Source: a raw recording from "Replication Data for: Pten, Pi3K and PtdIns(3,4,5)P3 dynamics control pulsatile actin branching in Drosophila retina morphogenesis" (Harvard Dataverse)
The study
The authors film live Drosophila retinas (pupal, inferred; exact age not recorded) by confocal microscopy, mostly one projected stack a minute for about an hour. They compare wild-type eyes with eyes altered in Pten, Pi3K or Rac, using reporters of junctions, F-actin, myosin II, PIP3 and other proteins. Pi3K makes PIP3 and Pten removes it.

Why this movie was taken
It is one of three listed junction movies of eyes mutant for Pi3K21B, the Pi3K regulatory subunit (deletion, EGUF method), in a collection that also has wild-type and pten3 junction movies. Grey is alpha-Catenin::Venus, marking adherens junctions. It is a single face-on view; in general each ommatidium has four cone cells inside two primary pigment cells, surrounded by lattice cells and bristles. There are 61 frames about 60 s apart, 0 to 60.0 min, at 0.106 µm per pixel (the copy is downscaled). No stimulus is recorded. Stacks were z-aligned, Gaussian-smoothed and projected, so depth is lost; no drift correction is listed. The eye is curved and the slab thin, so changes in visible area or brightness can reflect focus drift or bleaching, and whole-field shifts can be stage, focus or animal movement.

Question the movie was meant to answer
How do cell contacts and cell shapes in the retina behave over about an hour when Pi3K21B is missing, compared with wild-type and pten3 eyes?

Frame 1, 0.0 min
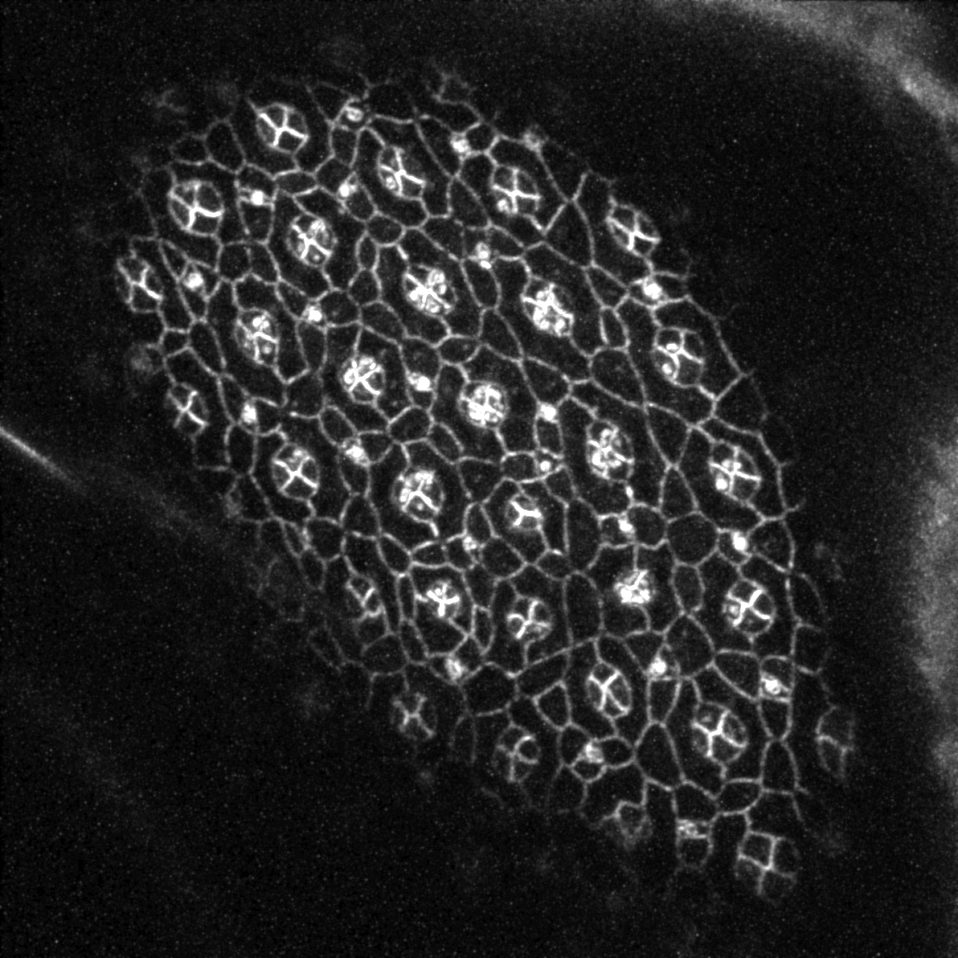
This is the apical junction network of a developing fly eye. In each ommatidium, four cone cells sit inside two primary pigment cells, and lattice cells and bristle groups separate neighbouring units. α-Catenin couples the cadherin–β-catenin complex to actin, so it outlines the contacts where adhesion meets cytoskeletal force. In other work on this tissue, lattice cell contacts repeatedly shorten under actomyosin tension and lengthen through branched, protrusive actin as the cells narrow and the lattice is refined. PI3K makes PIP3, which can promote Rac-driven actin branching, so losing Pi3K21B might weaken the expansion side of that cycle. The movie tests how contacts behave without it.

At the start, the epithelium is patterned and adherent: continuous α-Catenin outlines enclose nearly every in-focus cell. Cone cells share the brightest contacts, mostly crosses, though one small central ommatidium shows a three-armed junction and may lack a cone cell. Small rings within several quartets are probably photoreceptor junctions projected from below. Bristle groups form compact bright foci in the lattice. Lattice cells range from small and rounded to broad and polygonal rather than uniformly narrow, which fits incomplete or disturbed remodelling, although age and eye curvature could contribute. One frame cannot reveal whether contacts are pulsing.

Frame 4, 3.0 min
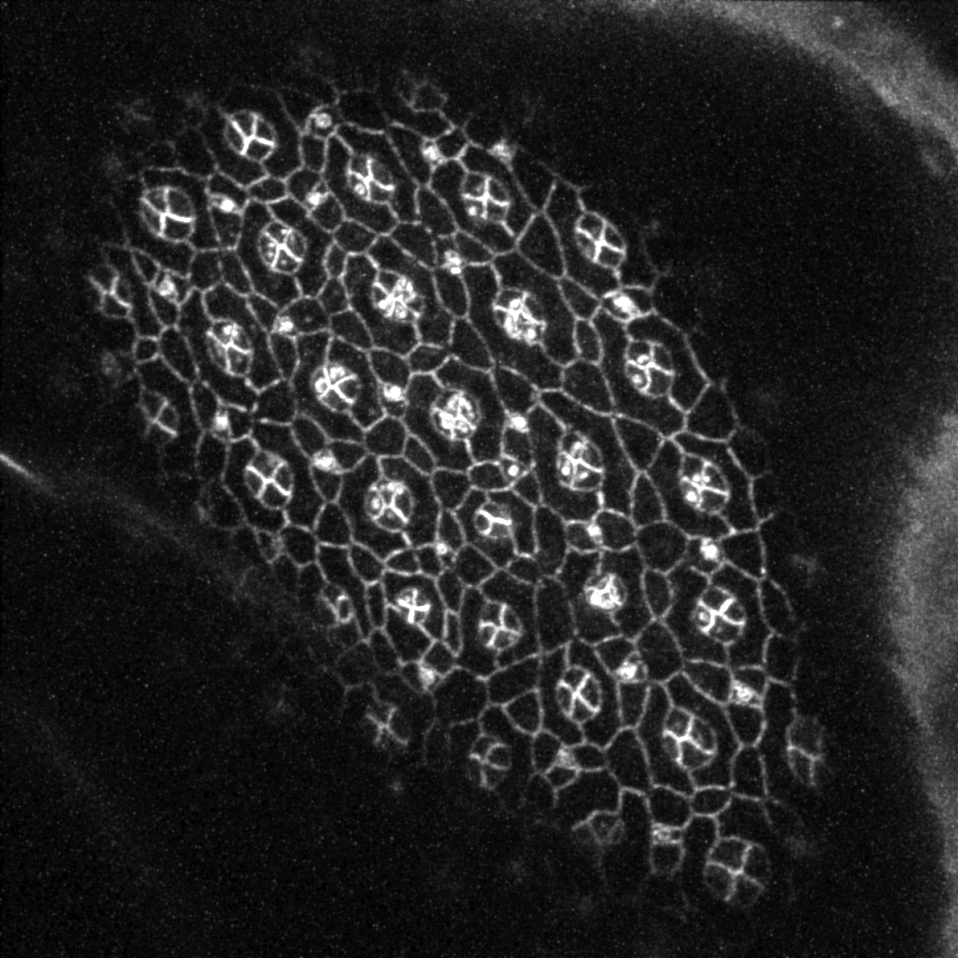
The epithelium keeps its cell neighbourhoods over these three minutes: I can follow the same lattice cells, bristle groups and cone quartets, with no clear neighbour exchange, division or cell loss. Its α-Catenin outlines stay continuous, so adhesion holds without Pi3K21B. Any small changes in contact length are not yet distinguishable from frame-to-frame variation, and three minutes is probably too short to judge a pulse that takes many minutes in other work. The whole eye shifts together, mostly between 2 and 3 min, which is animal or stage movement rather than cells migrating.

The small ommatidium keeps its three-armed cone junction throughout, which strengthens the idea that it lacks a cone cell, a patterning defect fixed before filming. A ring becomes clearer beside that junction, while the rings in several other quartets change in clarity and arrangement. These are probably deeper photoreceptor junctions sampled differently as the tissue moved, rather than newly assembled contacts.

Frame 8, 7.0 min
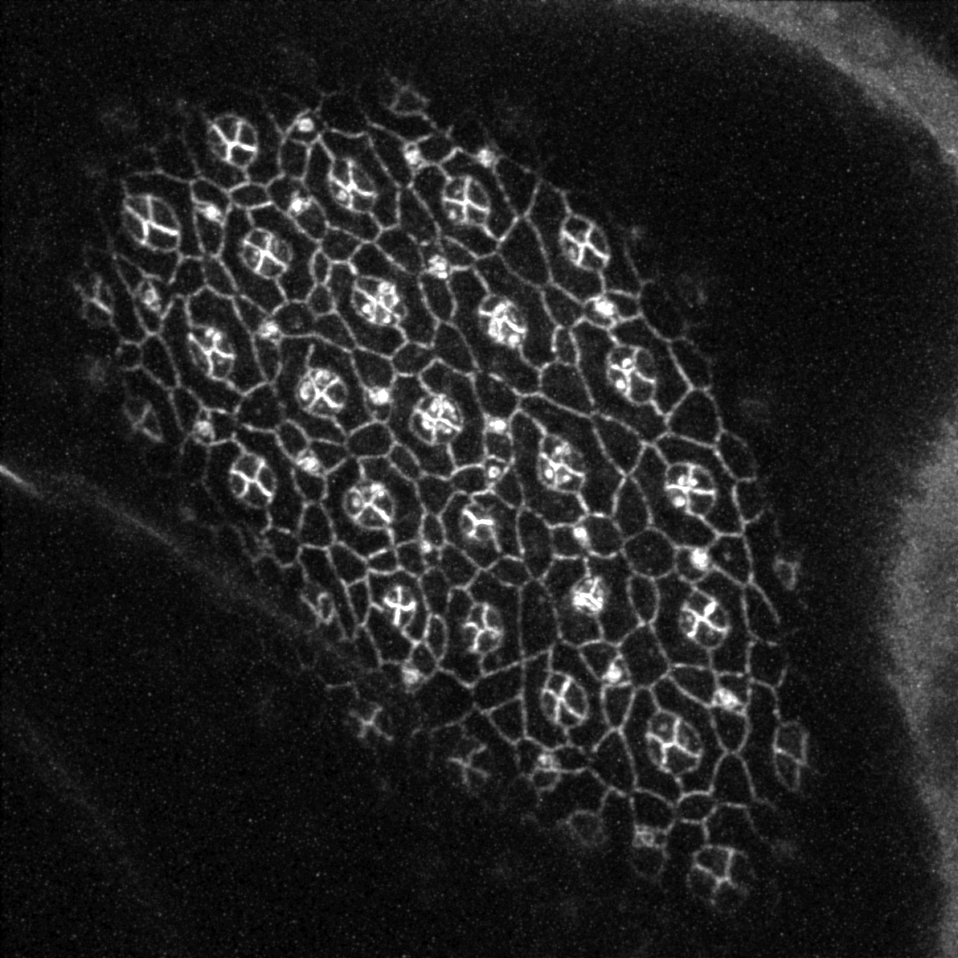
The epithelium is holding its architecture while single lattice cells begin to change apical size in different directions. Cone quartets, primary pigment cells, lattice cells and bristle groups remain neighbours, and I see no contact collapsing to a vertex, no exchange and no cell loss, so adhesion remains stable without Pi3K21B. A small lattice cell beside the bristle group just above the small central ommatidium has shrunk by roughly a fifth since 3 min, and another, low in the strip between two upper ommatidia, by about a quarter. A lens-shaped lattice cell just above a central quartet has grown by about 15% over the same minutes. Opposite changes in separate cells are not what a shared shift in focus would give, so local contraction and expansion are plausible, although actin and myosin are not imaged and no cell has yet reversed. The whole eye keeps drifting as a unit.

Cone–cone junctions also persist, including the small ommatidium's three-armed junction. Several quartets show fewer or less distinct rings, and one becomes almost a plain cross, while units along the lower margin dim. These changes together probably reflect the curved eye shifting relative to the imaged slab, not photoreceptors dismantling junctions.

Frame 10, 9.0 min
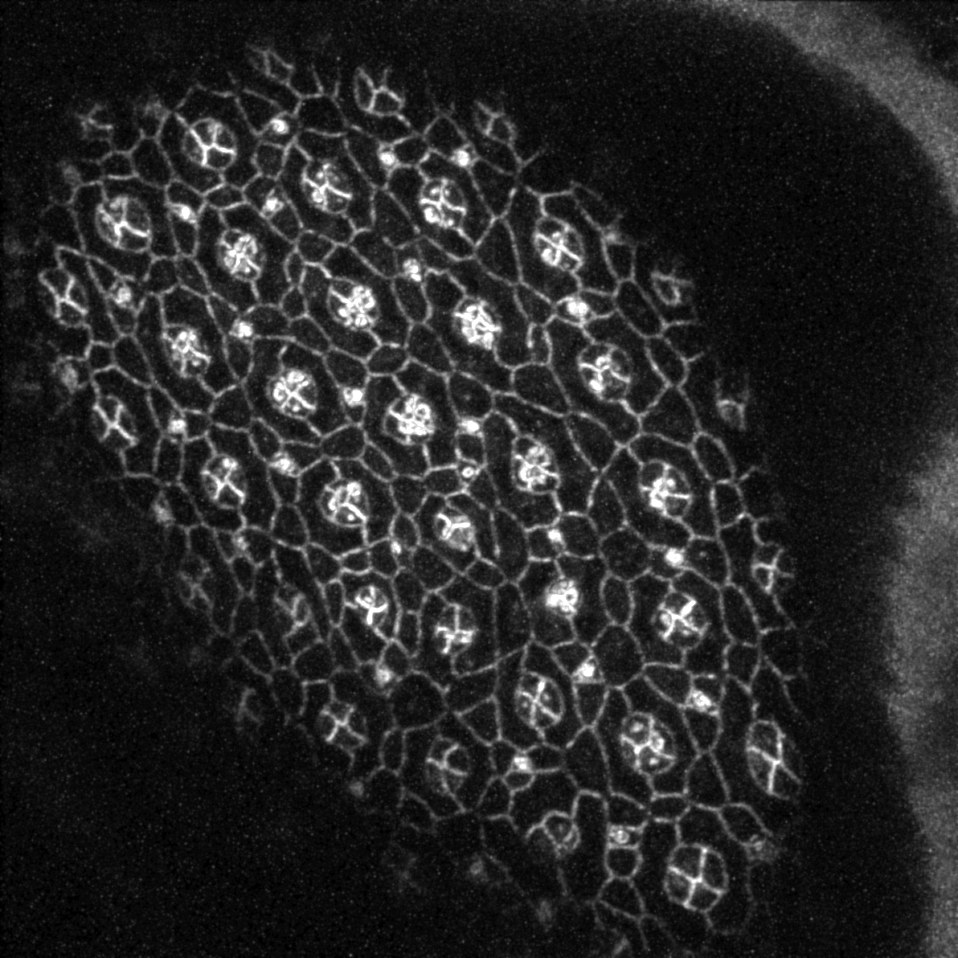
The lattice is holding its neighbour relationships while a lens-shaped lattice cell above a central quartet swells: by 9 min its apical outline is almost a fifth larger than at the start, its long contacts bowed apart between the same neighbours. Across the eye I can match the same cone quartets, pigment cells and bristle groups, with no clear exchange or cell loss.

Photoreceptor-like rings return within many quartets, including the one that had become almost a plain cross. Most of this happens between 7 and 8 min, just as additional ommatidia come into view around the eye's margin. Such rapid, tissue-wide recovery supports deeper sampling of a curved epithelium, rather than coordinated junction assembly or eye growth. The small ommatidium keeps its three-armed contact even as the signal beneath it changes, so that arrangement looks structural.

Adhesion therefore remains intact without Pi3K21B. The lens-shaped cell began to grow before the depth shift, and its fellow lattice cells did not grow with it, so its expansion is probably real, but the shift makes brightness unreliable over this interval.

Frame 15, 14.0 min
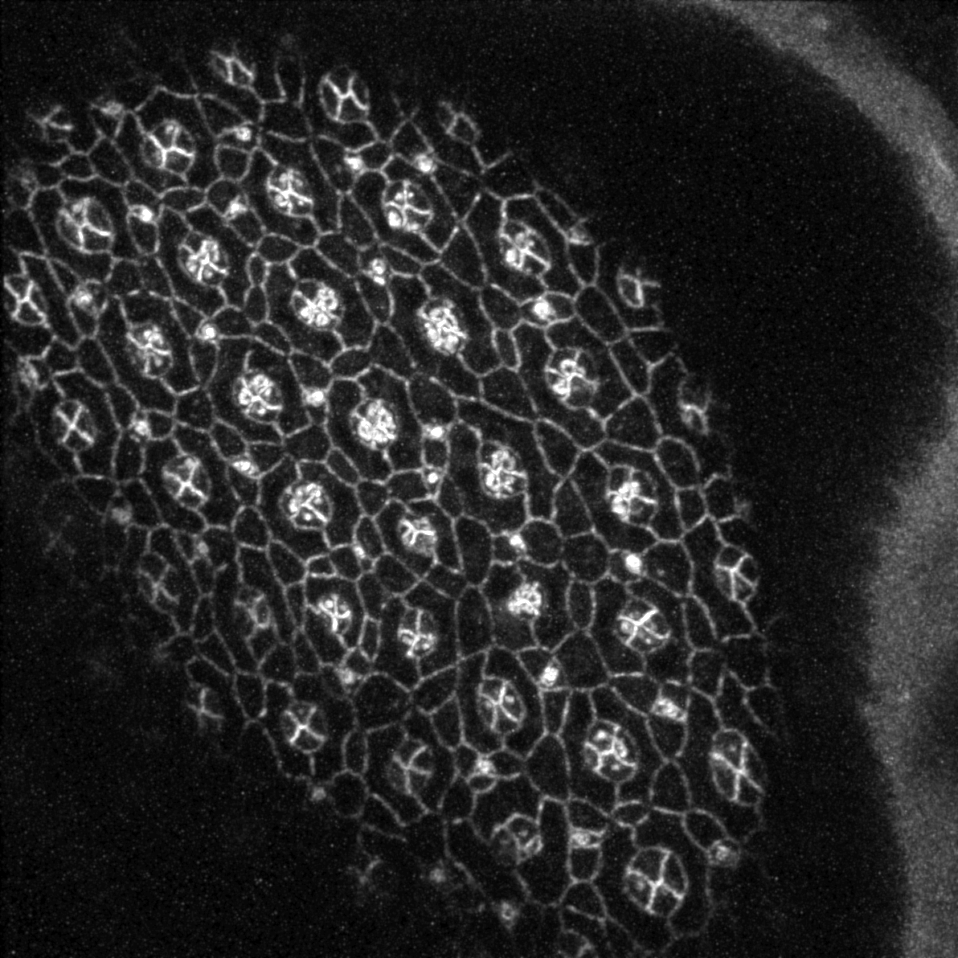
The epithelium keeps its neighbourhoods and continuous α-Catenin belts through this interval, so adhesion remains stable without Pi3K21B. Most lattice contacts meet at the same junctions and I see no completed exchange or cell loss.

The lens-shaped lattice cell above a central quartet has turned from expansion to shrinkage: its apical area peaks near 10 min and is more than a tenth smaller by 14 min, as its long contacts draw closer together. That is the first reversal in a single cell. Shortening by actomyosin after an expansion would look like this, though neither actin nor myosin is imaged. The slender lattice cell wedged between two ommatidia above centre stays narrow.

Photoreceptor-like rings crowd the central cone quartets more densely, while more complete cone crosses appear in ommatidia along the upper and lower-left margins. That centre-to-edge pattern fits slightly deeper sampling of the curved eye, not simultaneous junction assembly. The small ommatidium's three-armed cone contact persists. The eye drifts gradually, then shifts together most clearly from 13 to 14 min.

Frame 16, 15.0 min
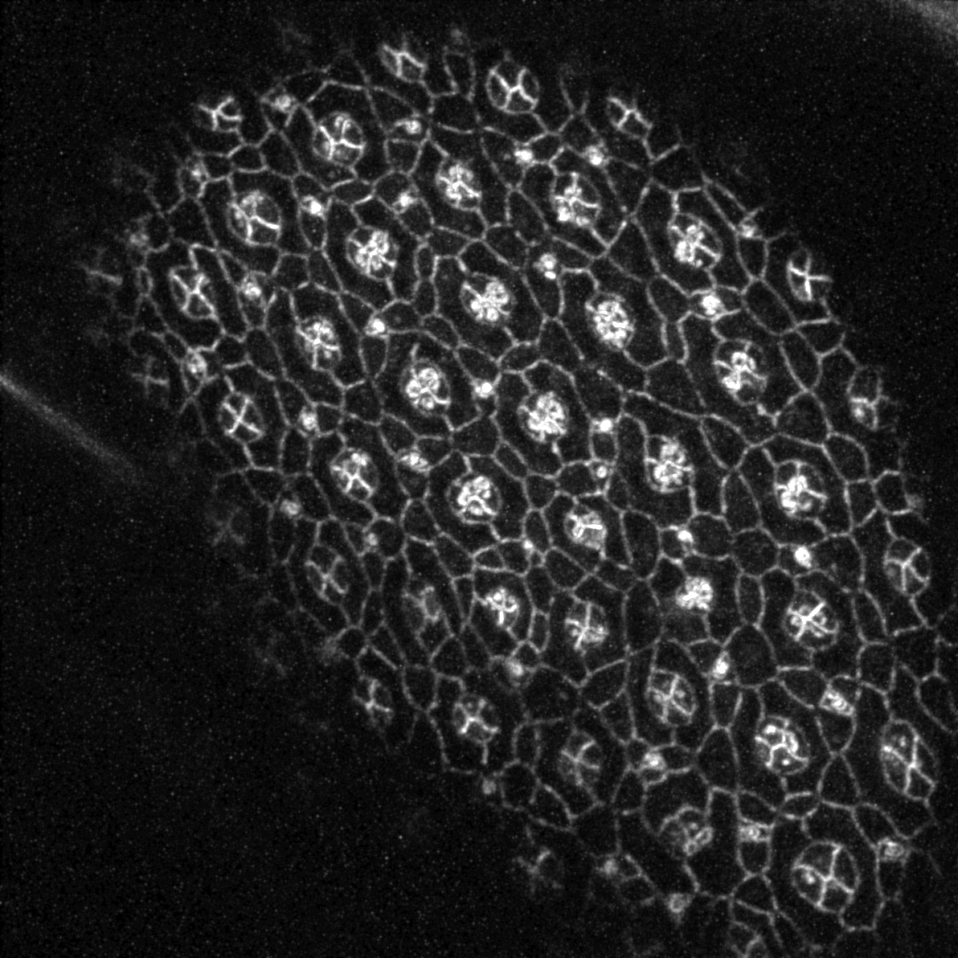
The retina's cells hold their contacts while the whole eye jumps sideways, by roughly one to two ommatidial widths in a minute. Cone quartets, primary pigment cells, lattice cells and bristle groups travel together with their spacing and neighbours unchanged, and the structure outside the eye moves with them. That means a stage recentring or a shift of the whole animal, since migrating or remodelling cells would have changed their relative positions. Ommatidia newly seen along one edge were simply outside the field before.

After allowing for this shift, I see no contact collapsing, exchanging or detaching within the minute. The lens-shaped cell above the central quartet is slightly smaller again, continuing the shrinkage that followed its peak near 10 min. The small ommatidium keeps its three-armed cone contact, and most central quartets keep their crowded photoreceptor-like rings, so the imaged depth probably changed little. Adhesion without Pi3K21B remains stable; one minute adds little about slow contact dynamics.

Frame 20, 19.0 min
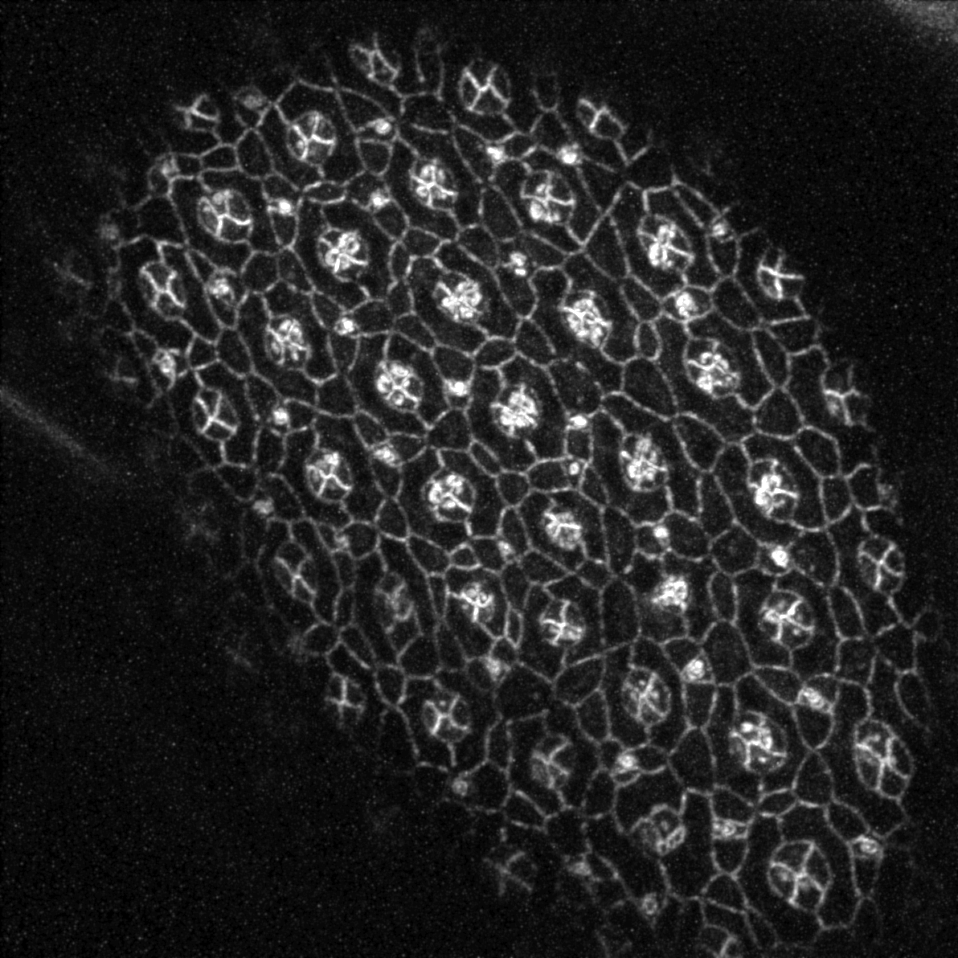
The lattice is rearranging at one place while the eye drifts as a whole, most noticeably after 17 min. At the top of the slender lattice cell wedged between two ommatidia above centre, a primary pigment cell and a neighbouring lattice cell share a short contact that has shrunk almost to nothing since the start. Four cells now meet at or near one point there, while the slender cell below has broadened by about a tenth since 15 min. Collapse of a contact to a four-way vertex can come before a neighbour exchange, but the cells could also slide back. Elsewhere adhesion holds without Pi3K21B, the cells I can follow keep their neighbours, and the small ommatidium keeps its three-armed cone contact.

A narrow lattice cell between two large ommatidia right of the eye's centre looks slightly rounder by 17–19 min, but the change is small. Nearby, one lattice contact stays faint and punctate throughout; it may hold less α-Catenin or lie partly outside the imaged depth.

An upper ommatidium shows a plainer cone cross, and units along the left margin dim, probably because the curved eye is sampled slightly more superficially rather than because junctions are being lost.

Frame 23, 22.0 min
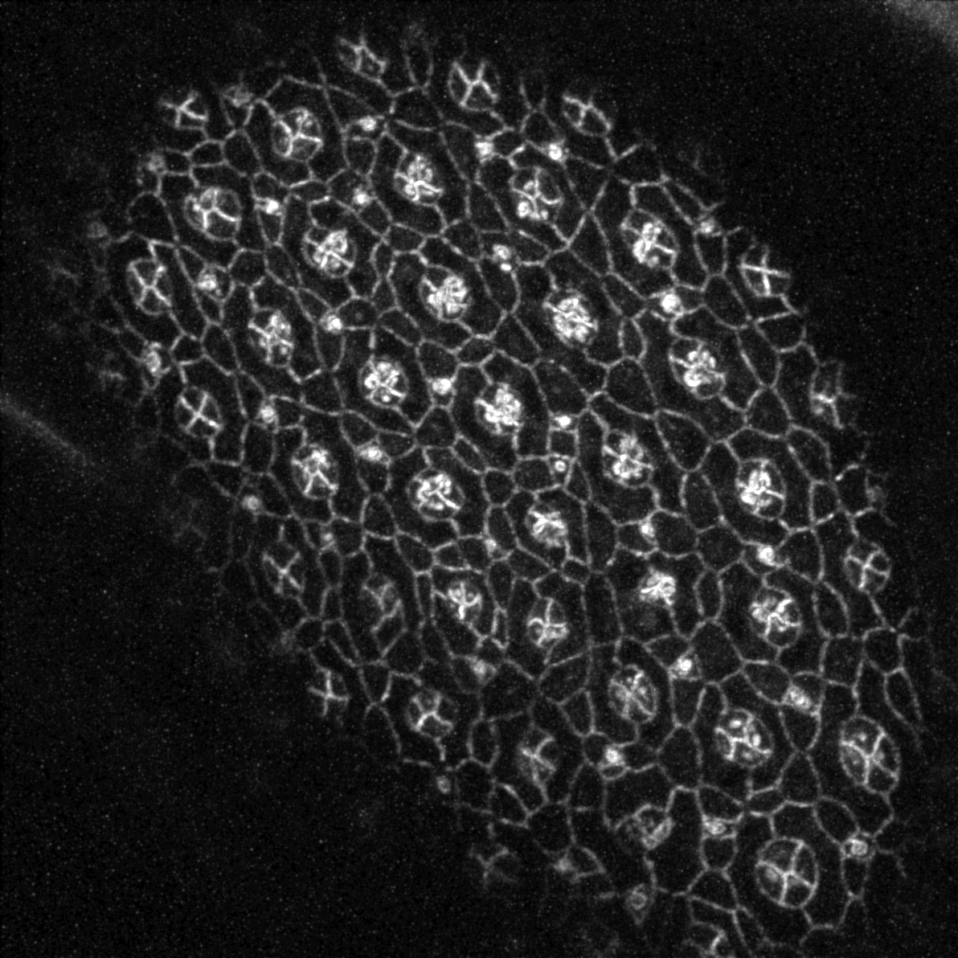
A lens-shaped lattice cell just above a central cone quartet continues the shrinkage it began after 10 min. Its area falls by another tenth over these three minutes, to about a quarter below its peak, as its long contacts draw closer together while it keeps its place between the same neighbours. Having first expanded and then narrowed, it has now gone through both phases of a possible contact cycle once. The larger lattice cells nearby and the adjacent quartets do not shrink with it, so whole-eye drift alone is an unlikely cause. Local actomyosin contraction is a plausible driver, but myosin is not imaged and a depth shift could contribute.

The faint, punctate contact nearby becomes more continuous by 21–22 min. Its α-Catenin may be redistributing, or the junction may have moved into the imaged slab; either way, it was not permanently broken.

At the top of the slender cell above centre, four cells still meet almost at a point. Elsewhere the neighbourhoods hold, including the three-armed cone junction, and adhesion remains stable without Pi3K21B.

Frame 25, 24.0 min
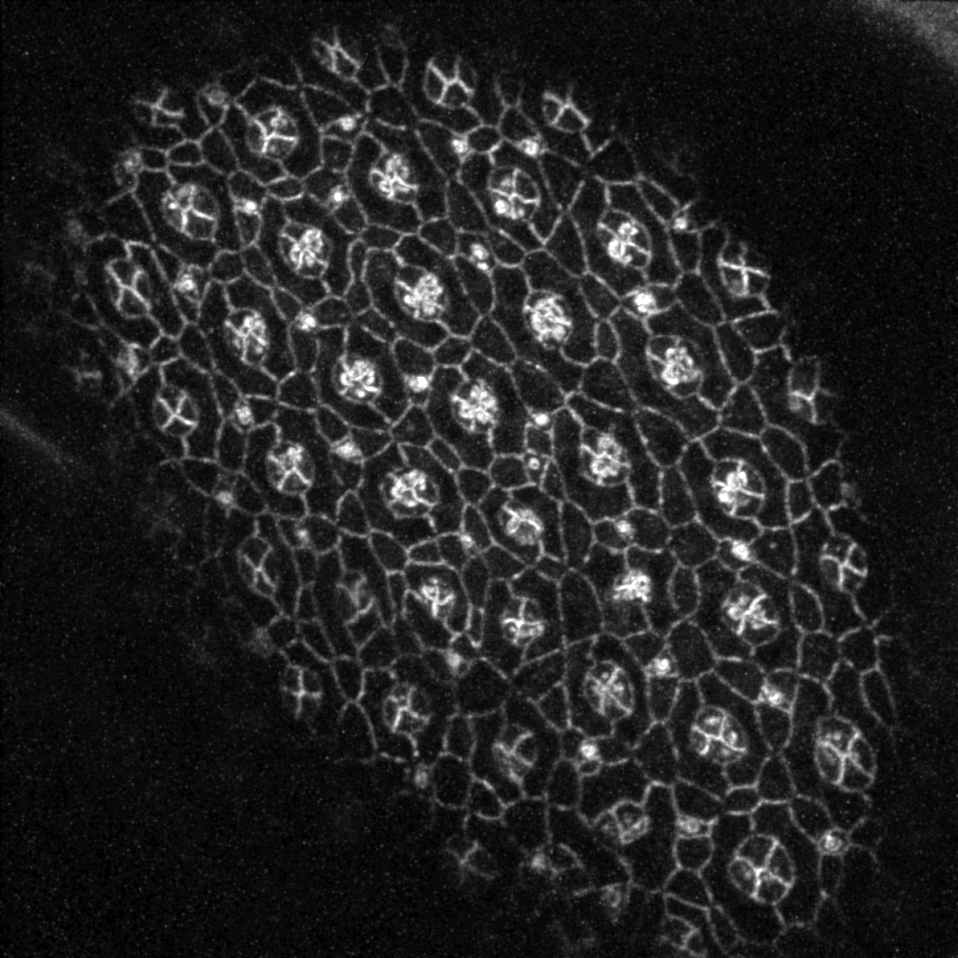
The lattice keeps its continuous α-Catenin contacts, so adhesion without Pi3K21B still holds while individual cell shapes change little over two minutes. The lens-shaped cell above the central quartet stops narrowing; its area is a few per cent above the 22 min low, too little to call re-expansion. The slender cell wedged between two ommatidia above centre is still a strip with nearly parallel contacts, but it is somewhat broader than at 14 min. At its top, the cells still meet close to a four-way vertex, with no clear sign which pair will share the next contact.

From 23 to 24 min, cone quartets, pigment cells and bristle groups shift together, as moving tissue or stage would, without cells sliding past one another. An upper ommatidium shows its cone cross more plainly, probably because a slightly different depth is sampled. The small ommatidium keeps its three-armed contact. Two minutes cannot show whether slow contact expansion is impaired.

